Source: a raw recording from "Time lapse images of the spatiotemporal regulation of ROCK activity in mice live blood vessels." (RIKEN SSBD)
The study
The authors image subcutaneous arterioles of living mice by two-photon microscopy before and after focal laser ablation, used as a model of vasospasm. Different mice carry sensors for ROCK, ERK, PKA or smooth-muscle calcium; some receive drugs or PBS.

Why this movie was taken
One of several recordings of a FRET ROCK sensor in mice given hexamethonium (ganglionic nicotinic blocker; dose unknown, presumably given beforehand), alongside control, PBS, atropine and fasudil recordings. Top: grey, total sensor fluorescence (structure, not activity). Bottom: FRET/CFP ratio relative to baseline, blue 0.8 through green 1.05 to red 1.3 (higher = more ROCK activity), dimmed where weak, grey where saturated. Channel identities are inferred. One optical plane, field 145 x 36 µm, 43 frames 5.01 s apart. Only frame 1 is baseline; frames 2-18 are black, and imaging resumes at frame 19 (91 s). Ablation fell in this gap, unfilmed, perhaps with more than one shot; saved target 44% across, 77% down. The sensor is not specific to smooth muscle; ratios are unreliable in burned tissue and flowing blood. Focus and motion are uncorrected.

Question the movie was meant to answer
With hexamethonium, do vessel shape and ROCK sensor ratio differ before and after ablation, and if so where and when?

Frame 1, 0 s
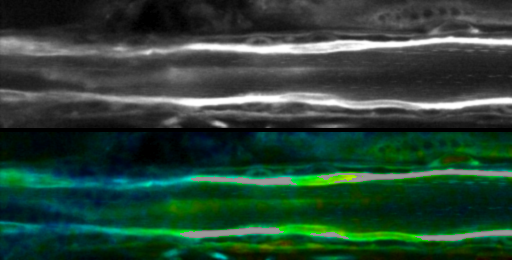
This is a living arteriole cut lengthwise by the optical plane, so its wall appears as two bright bands around a lumen roughly 15 µm wide. Endothelium lines such vessels, and encircling smooth muscle sets their calibre. Calcium-activated myosin light chain kinase drives contraction, while RhoA-activated ROCK sustains it by inhibiting myosin phosphatase. Sympathetic nerves normally add tone. Hexamethonium should block transmission in the autonomic ganglia, but not direct muscle activation by injury, local mediators or noradrenaline released from damaged nerve endings. The coming ablation therefore asks whether constriction and ROCK activation can arise without ganglionic relay.

At baseline the arteriole is open, with no focal constriction; its walls run nearly parallel, with gentle undulations. Short streaks along the lumen probably mark blood cells in flow. The sensor is strongest in the wall, most likely in smooth muscle, though endothelium may contribute. Where readable, the mid-segment wall has a ratio near or modestly above 1.05, falling below 1 toward one end, where the wall is also dimmer and perhaps partly out of focus. That gradient need not mean different ROCK activity. Much of the wall, including the saved target, is saturated, so its resting activity cannot be read, and one frame cannot establish stable tone.

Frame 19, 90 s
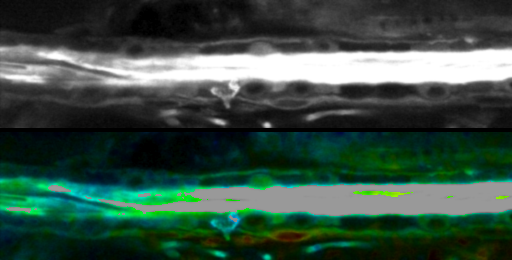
The arteriole has constricted strongly along nearly the whole visible segment. Its paired walls have drawn into a band about 9 µm wide, from roughly 18 µm outside to outside, and only slits remain where the lumen was, clearest toward the dimmer end. A focus shift could exaggerate this, but the surrounding sheath stays near its old position while gaps and rounded cell profiles open between it and the wall, so the muscle layer has probably pulled inward. A bright, ragged scar beside the wall marks the ablation.

The constriction extends far beyond the scar, suggesting that injury depolarisation, calcium or released mediators spread through coupled muscle. If the ganglionic block was effective, this did not need that relay; local nerve endings could still contribute. Bunching of the wall probably explains its brighter sensor signal. Most of it is saturated and the readable strips range from below 1 to about 1.1, so they establish no general ROCK rise. Onset and speed went unfilmed.

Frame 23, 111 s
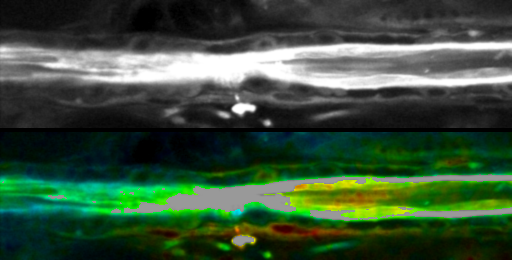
The arteriole is now reopening at a distance from the injury while the segment beside the scar stays clamped. The wall held tight until about 100 s. A lumen then appeared in the far segment by 106 s and is now about 6 µm wide, with the outer diameter up from 9 to 12 µm. A rounded sheath cell flattens as the wall moves out, so this is true widening and not just a focus shift. Muscle there is probably relaxing as calcium and depolarisation fade, letting blood pressure push the wall apart. Near the scar, continuing local stimulation or damage probably sustains the closure.

The scar flared at 95 s, perhaps from another laser shot, leaving a compact bright remnant outside the vessel.

The sensor ratio reads about 1.1–1.2 in the reopened segment, highest next to the closed part, where the same wall read about 1.06 at baseline. On the opposite side it has only crept from about 0.95 to 1.0. ROCK activity may be rising, but the first reading mixes wall with lumen, the closed segment is saturated, and fibres just outside the injured wall climb even further, from about 1.04 at baseline to 1.2, so part of the shift may be a local optical or burn effect.

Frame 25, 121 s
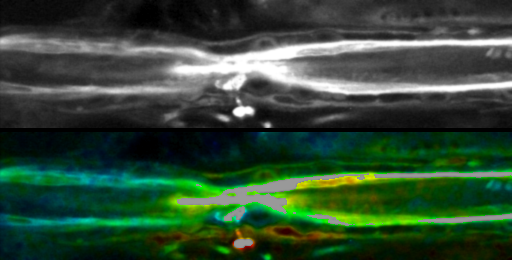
The relaxation has now spread to the other side of the injury, leaving a short hourglass-shaped spasm beside the burn. That flank began to part by 116 s and is clearly open at 121 s, its outer diameter up from about 10 to 16 µm; the displaced sheath supports true widening. The first flank has widened further, to about 14 µm. Muscle away from the injury is probably losing calcium-driven tone and yielding to blood pressure, while damaged or locally stimulated muscle stays shut at the waist. From there a dense tongue reaches into the newly opened lumen. It is most likely constricted wall folded inward or arching above or below the plane: its readable edge has a ratio near 1.1, close to the neighbouring wall, and a fainter streak lay in the same place at baseline. A ragged clump now separates from the wall's outer edge, probably burned tissue.

The ROCK sensor ratio along the newly opened flank has slipped from about 1.0 to 0.97, close to its baseline of 0.93, so the small earlier rise there was transient or partly optical. On the other flank, readable wall stays near 1.1–1.2 although it widens, but the lumen reading has dropped, suggesting wall signal contaminated it earlier. The waist's core remains saturated, leaving its ROCK activity unknown.

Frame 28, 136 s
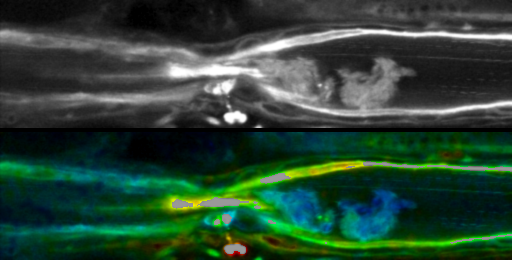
Clot-like material is entering the lumen beside the injury as the arteriole reopens. At 126 s a soft haze fills the tapering end of the first flank; by 131 s a ragged mass about 17 µm long lies in that flank, and by 136 s a second spreads from the waist. Both are probably platelet-rich aggregates that formed where ablation damaged the endothelium, though torn wall or burned debris could contribute. They emerge on the first-flank side only. The dense tongue on the other side stays in place and keeps a wall-like ratio of about 1.1 or more, so it is separate from the plug. The first mass deforms but stays near one wall, so it may be adhering. Flow-like streaks return from 126 s, but flow direction is unclear.

The first flank has widened from about 14 to 22 µm, beyond its baseline calibre, and its wall thins; muscle there is probably relaxing under pressure. The other flank reaches about 18 µm, while the waist stays narrow.

The first flank's readable wall still reads about 1.1–1.2 despite dilation, so ratio and calibre do not track simply. The aggregates read about 0.9, but moving, newly arrived material has no baseline, so this need not mean low ROCK activity.

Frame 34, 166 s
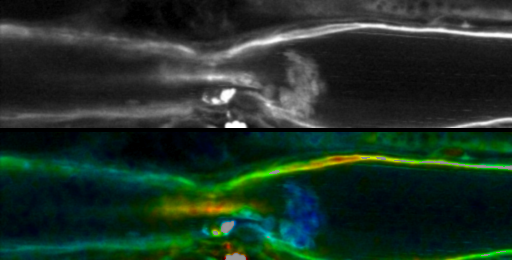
The injured arteriole has grown, shed and begun rebuilding a probable platelet-rich clot. The masses joined into an aggregate about 47 µm long by 146 s, but by 151 s only a remnant of about 12 µm stayed at the waist; most probably broke away as an embolus. Sudden volume loss of this kind marks embolisation in other laser-injured arterioles (PMC10771506). Renewed growth from the same spot suggests that injured wall remains adhesive. The aggregate's anchored base and free tip suggest flow from the waist into the first flank.

Both flanks keep dilating, the first from about 23 to at least 29 µm and the other from about 18 to 25 µm. The waist opens only slightly, its outer wall parting from a blurred central band.

As that band dims out of saturation, its sensor ratio becomes readable at about 1.15–1.2. A fainter streak in the same place read about 1.05 at baseline, so the band is probably wall arching above or below focus. Its rise is consistent with ROCK activity in the spasm, but blur, changing depth and burn damage make that weak evidence. A similar rise along one side of the dilated flank could reflect stretch-activated ROCK. The opposite wall stays near 1.05–1.1, and the other flank near or below 1.

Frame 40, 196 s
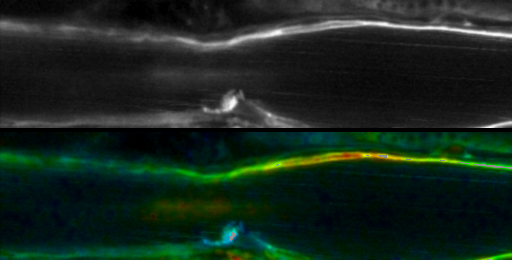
The spasm is now releasing at the injury itself, and flow-like streaks pass through the waist. Between the opposite wall and the burned tissue, the channel widens steadily from about 9 to 13 µm. The other flank reaches about 27 µm, while the first changes little where both walls remain visible, so its dilation may be levelling off.

The clot-like aggregate grew to about 30 µm at 171 s, then mostly vanished within 5 s. A smaller mass beside the first flank's wall at 186 s was gone by 191 s, leaving only a tuft on the burn. Each mass has been smaller than the last. Stronger flow through the opening waist may be stripping platelets faster, but this could equally be the low point of a repeating cycle, because the burned wall still holds material.

The central band fades as the waist opens, as expected if it was constricted wall above or below focus that is now moving away from the plane. The first flank's visible wall stays around 1.15–1.2 despite dilation, while the opened waist reads about 1.05–1.1, so high ROCK signal does not simply mark the spasm.

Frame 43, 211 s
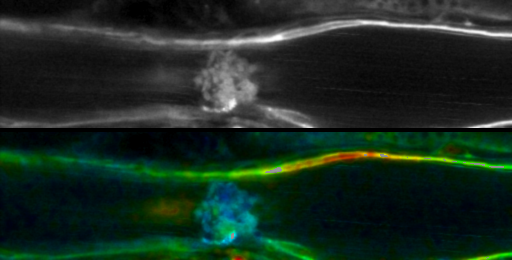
The injury site is rebuilding its clot, this time as a compact plug growing across the channel instead of a trailing tongue. The tuft left on the burn builds inward in every frame, from about 8 µm tall at 201 s to 11 and then 17 µm, nearly touching the opposite wall. Its lobed texture fits recruited platelets packing onto an adhesive base, perhaps stabilised by ADP, thromboxane or thrombin. The burned wall therefore stays thrombogenic even with the waist open. Faint flow-like streaks persist in both flanks, so blood may still pass around the plug outside this plane.

The wide part of the first flank stays dilated, but the vessel draws in on both sides of the plug. The other flank next to the waist narrows from about 23 to 20 µm, and at the last frame the first flank's shoulder shifts inward by about 1.5 µm, while surrounding tissue and wall farther away hardly move. Platelet-derived constrictors could cause this, but the wall also sharpens, so a small change of focus remains possible.

The plug still reads mostly below 0.95. The opposite wall at the waist reads about 1.05–1.1 and the dilated flank about 1.15–1.25, so regrowth brings no clear change in ROCK signal; a spreading saturated patch hides part of the wall between them.

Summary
Arteriolar smooth muscle sets calibre through calcium-driven contraction, which ROCK can prolong by inhibiting myosin phosphatase. At 0 s this arteriole was open. By 90 s, after the unfilmed ablation, it had constricted along almost the whole visible segment, from about 18 to 9 µm outside diameter. One flank reopened from 106 s and the other from 116 s, leaving a spasm beside the burn that released by about 196 s. Relaxing muscle probably yielded to blood pressure, and both flanks dilated beyond baseline, the first reaching at least 29 µm.

As the lumen reopened, probable platelet-rich material entered from the injured wall. Masses appeared from 131 s, joined by 146 s and were mostly lost by 151 s. Regrowth was largely shed again after 171 s, and a compact plug nearly spanned the visible channel by 211 s, when the vessel beside it narrowed slightly. Constriction and thrombus formation thus overlapped but followed different courses: the spasm opened while the clot repeatedly rebuilt.

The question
Partly. Shape clearly differs: wide constriction at 90 s, a focal waist at 121–166 s, and flanks wider than baseline by 166–211 s. The sensor ratio differs locally. One wall of the first flank rose from about 1.06 at 0 s to 1.15 by 111 s and 1.15–1.2 through 211 s, while the other flank stayed near 0.93–1.0. The central band rose from about 1.05 at baseline to 1.15 by 151 s, but it is blurred and probably out-of-plane wall. Saturation hides the wall during peak constriction, so the movie cannot say whether ROCK drove the spasm. With one baseline frame and one vessel, it shows constriction despite hexamethonium, not the drug's effect. Wide constriction also appears in the control, PBS and fasudil recordings checked; in the fasudil mouse parts of the wall rose by a similar 0.08, so a local rise is not proof of ROCK activity.

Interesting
The vessel dilated beyond baseline after spasm, whereas the fasudil vessel returned only to its starting calibre. Resting muscle here may have held tone, perhaps myogenic, that injury-released dilators, metabolites or muscle damage removed. The widening is fairly certain, its cause is not. Longer baselines, nitric oxide synthase or adenosine-receptor blockade, and a later constrictor challenge would separate these.

The ratio stayed high in one dilated wall. Smooth muscle RhoA is activated during pressure-induced constriction (PMC6777979), so stretch could activate RhoA–ROCK without restoring calibre, or endothelium could contribute. The rise remains when wall of equal brightness is compared and after that stretch left saturation, so clipping is an unlikely cause; focus, a change in which cells lie in the plane, or a non-ROCK shift could still explain it. My confidence is low. A phosphorylation-dead sensor, more fasudil vessels and cell-specific expression would test this.

The clot carried sensor fluorescence, grew and shed repeatedly, and usually read near 0.9. Recruited platelets may express the sensor, and weak contractility could leave aggregates loosely packed: blocking platelet myosin makes thrombi unstable, with frequent embolisation (PMC10877441). But aggregates in the fasudil vessel read about as low, so this value may simply be how blood cells read here. Cycling is clear, platelet identity probable and the ROCK link speculative. Labelled anti-GPIb antibody, a fibrin marker and platelet-specific sensor mice would test it.

